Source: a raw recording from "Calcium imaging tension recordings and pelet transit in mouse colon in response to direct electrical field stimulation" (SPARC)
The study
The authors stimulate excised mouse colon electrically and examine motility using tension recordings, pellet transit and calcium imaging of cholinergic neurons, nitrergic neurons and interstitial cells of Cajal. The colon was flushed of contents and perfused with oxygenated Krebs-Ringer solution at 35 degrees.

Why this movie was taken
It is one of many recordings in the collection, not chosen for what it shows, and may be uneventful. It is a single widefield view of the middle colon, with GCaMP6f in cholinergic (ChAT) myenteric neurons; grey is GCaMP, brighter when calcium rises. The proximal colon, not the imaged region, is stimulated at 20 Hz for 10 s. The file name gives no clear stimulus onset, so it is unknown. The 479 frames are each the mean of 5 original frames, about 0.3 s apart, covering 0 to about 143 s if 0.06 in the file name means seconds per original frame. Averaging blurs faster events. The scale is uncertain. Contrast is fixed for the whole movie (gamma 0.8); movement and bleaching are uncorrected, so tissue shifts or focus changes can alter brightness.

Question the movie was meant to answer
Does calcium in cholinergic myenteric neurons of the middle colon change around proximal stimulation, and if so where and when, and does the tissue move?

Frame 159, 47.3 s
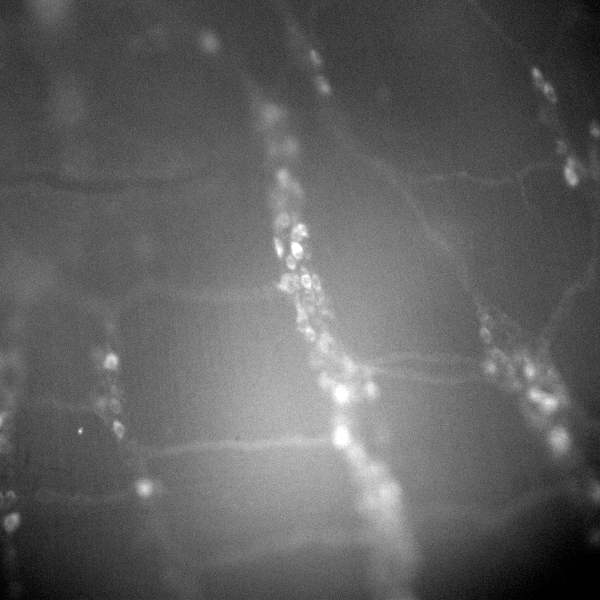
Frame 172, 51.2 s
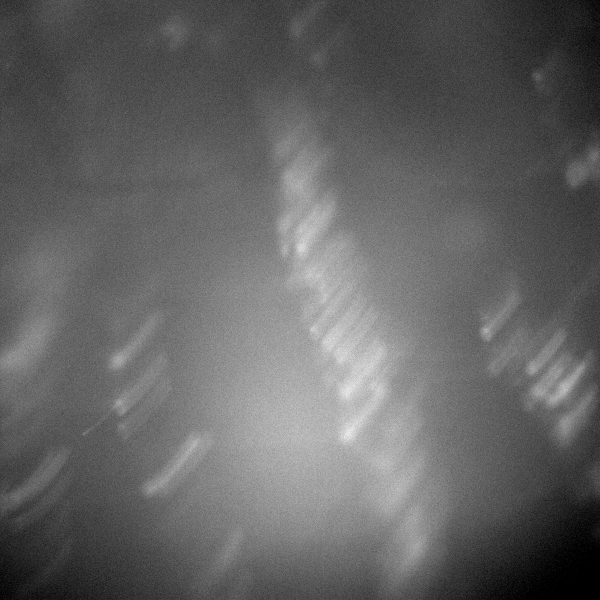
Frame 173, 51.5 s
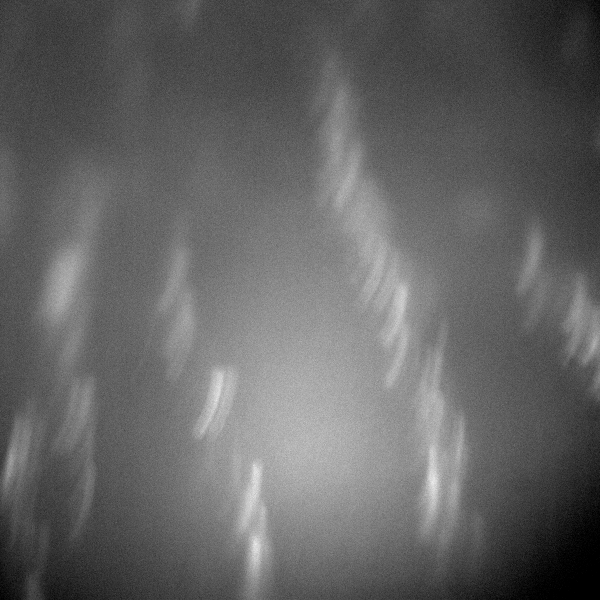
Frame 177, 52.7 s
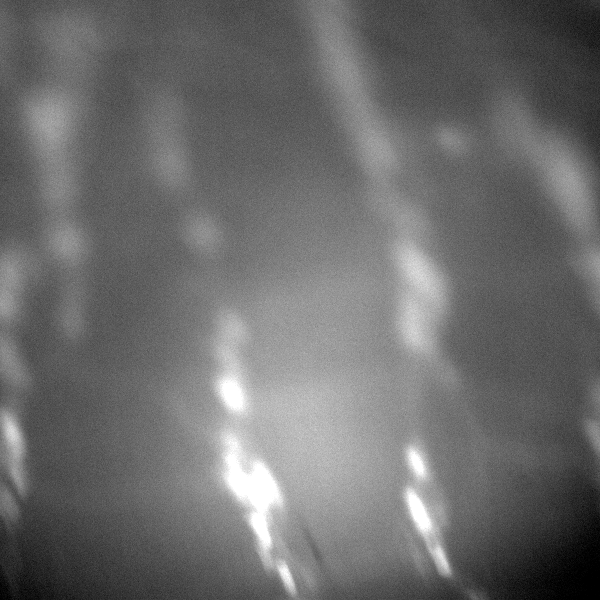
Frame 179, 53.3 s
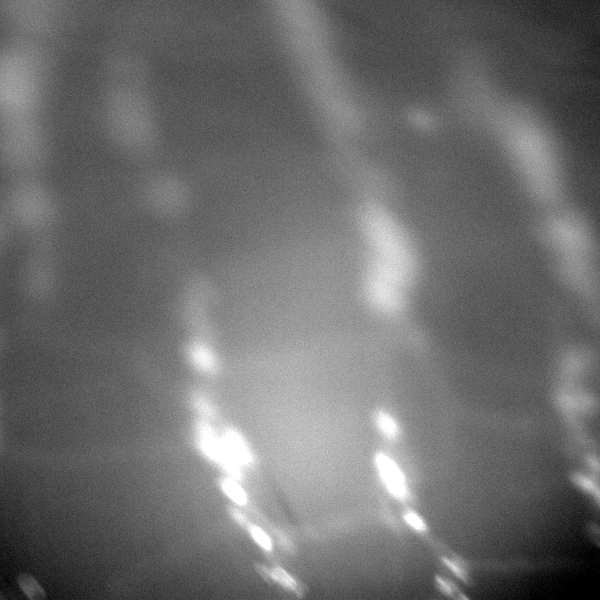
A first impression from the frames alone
The second neuronal phase overlaps a slow slide of the wall, so stretch may recruit it. Seen: after about 43 s the plexus creeps sideways by a small distance while new somata brighten, well before the jerk at 51.2 s. Inference: the causal order between phase two and muscle may be circular. Mild early contraction or distant pull could excite mechanosensitive neurons, which then strengthen the contraction. Equally, the neurons may cause the creep. Known: some enteric neurons respond to mechanical deformation.

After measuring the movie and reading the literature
Late neuron wave accompanies wall slide; stretch cause unproven
In this one recording, a second wave of gut neurons lights up late in the electrical stimulation, at about the moment the gut wall starts to slide; two other recordings slid a similar distance without such a wave, so sliding alone does not seem to be enough, but whether it contributes was not tested.

The tests that would settle cause (imposed stretch, synaptic block, paralysis that spares neuronal calcium) could not be run. What follows separates what is seen from what is inferred.

Seen. A proximal electrical train is followed by two waves of calcium in cholinergic neurons of this piece of mouse middle colon. The first starts at frame 123-125 and peaks near frame 136; the second grows from about frame 147 until the wall jerks at frame 172. In a fixed comparison, 29 of 74 somata gain more than 0.10 in the second wave. Most had also responded in the first. The rise persists with wide apertures, and different somata are bright, notably in the right-hand ganglion. Focus contributes something: that ganglion sharpens, and 11 of 30 fibre points rise as well.

The slide is also real, and larger than described: about 21 px left and 13 px down by frame 164. It starts slowly near frame 132 and accelerates near frame 147. In six fit windows it ties with or precedes the soma rise, by up to 3.5 averaged frames. Indicator lag could explain part of that, so order does not prove cause, but it does not favour the second wave driving the slide.

Two of two other cholinergic recordings with a comparable slide in the same frames, about 15 px, showed no population wave: 4 of 85 and 1 of 59 cells rose. Adding the main movie's gains to those cells would have given about 30 and 21. Against this, strain was greatest in the main movie (1.8% against 1.0-1.4%), and a cell in one control did brighten during its slide. A third recording barely moved then and is no test. Local strain was measured too unreliably to say which cells it affects.

Inferred. With the frame rate and start time in the likely source paper, the second wave begins about 6.5 s into the 10 s train and the jerk follows its end. That paper, PMC11937701, describes slow accumulation of cholinergic activity before contractions that follow proximal stimulation, and a distal pre-contraction about 8 s after onset that might move the wall. Most of this finding is therefore probably its build-up. What is left over is one close coincidence of wave and slide, and two slides without a population wave. A slide alone seems insufficient; a contribution from stretch in a primed network remains possible and untested.

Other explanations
1. STRETCH OR COMPRESSION RECRUITS OR AMPLIFIES PHASE TWO. About 18%. For: slide onset ties or leads in 6 of 6 fit windows, though GCaMP lag could produce part of that; largest strain in the movie with the wave; mechanosensitive neurons exist in mouse colon (RAMEN 15% of colonic myenteric neurons); a cell brightens during the other4 slide. Against: 2 of 2 comparable slides with no population wave; most mouse RAMEN fire for about 1-2 s while this wave grows for about 6 s. Slowly adapting tension-sensitive interneurons are known in guinea-pig colon. Local strain cannot decide it (reliability 0.29).

2. LOCAL NEURONS CAUSE THE SLIDE. About 14%. For: the paper's early cells precede movement. Against: phase-two somata do not lead the slide; slides in other2 and other4 occur while calcium falls. Phase-one neurons could still drive it: the first leftward leg starts at about frame 131-132, after their rise.

3. DISTAL PRE-CONTRACTION OR STIMULUS-LONG RELAXATION MOVES THE WALL (part of the favoured explanation). Paper: distal pre-contraction 8.2 +/- 2.8 s after proximal EFS onset; slide accelerates at about 6.4 s on the corrected axis. Image orientation unconfirmed.

4. FOCUS OR MOVEMENT MAKES MOST OF THE RISE. About 8%. For: the right ganglion sharpens from about frame 162; 11 of 30 fibre points also rise. Against: wide apertures rise too and different somata are bright than in phase one.

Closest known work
PMC11937701 (opened, passages): nearest. Same preparation and stimulus; slow accumulation of cholinergic activity before a contraction after EFS. Left over here: the close timing of one second wave with a wall slide, and two slides without a population wave.
PMC3388088 (opened, passages): mouse colon myenteric neurons respond directly to ganglion deformation, mostly rapidly adapting. Differs: imposed intraganglionic injection, voltage dye, no train.
PMC4602087 (opened, passages): review; slowly adapting tension-sensitive interneurons in guinea-pig colon. Differs: imposed stretch, other species.
PMC9991307 (not opened; abstract opening only): distension-induced calcium influx in mouse enteric neurons.
PMC4639702 (not opened; abstract opening only): GCaMP3 with motion tracking in murine colon.

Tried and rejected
- Focus as sole cause: sigma 1.5, 4, 7 all rise. Limited by 11/30 fibre points also rising.
- Local strain per soma: no correlation, but split-half reliability 0.29; withdrawn as evidence.
- Breakpoint precision: a check's narrow interval did not hold across fit windows.
- Power of the other-movie negatives: injected main-movie gains give 30.2/85, 19.8/58 and 21.4/59 cells >0.10 on average against 4, 2 and 1 observed.
- Movement-only control before stimulus: 10% of cells on average, max 22%; early motion includes focus change.
- Spatial sweep of onset: none with x or y.
- Lenient rise count gave 14/85, 15/58 and 4/59 in the other ChAT movies, where means fall; the fixed window is preferred.
- AVERAGING AND PROJECTION: each frame averages 5 originals, which blurs order below about 0.3 s and could not create a rise lasting over 20 frames; it limits the order test. Landmarks were picked from maximum projections including phase-two frames, in all four movies, which favours active cells; the other movies still gave few. Gamma was inverted; 8-bit clipping touched some pixels. Widefield view cannot see out-of-plane strain.
- nNOS movie: whole-field contrast peaks at frame 135 and decays with under 3 px displacement to frame 165, then a jerk; somata not tracked.

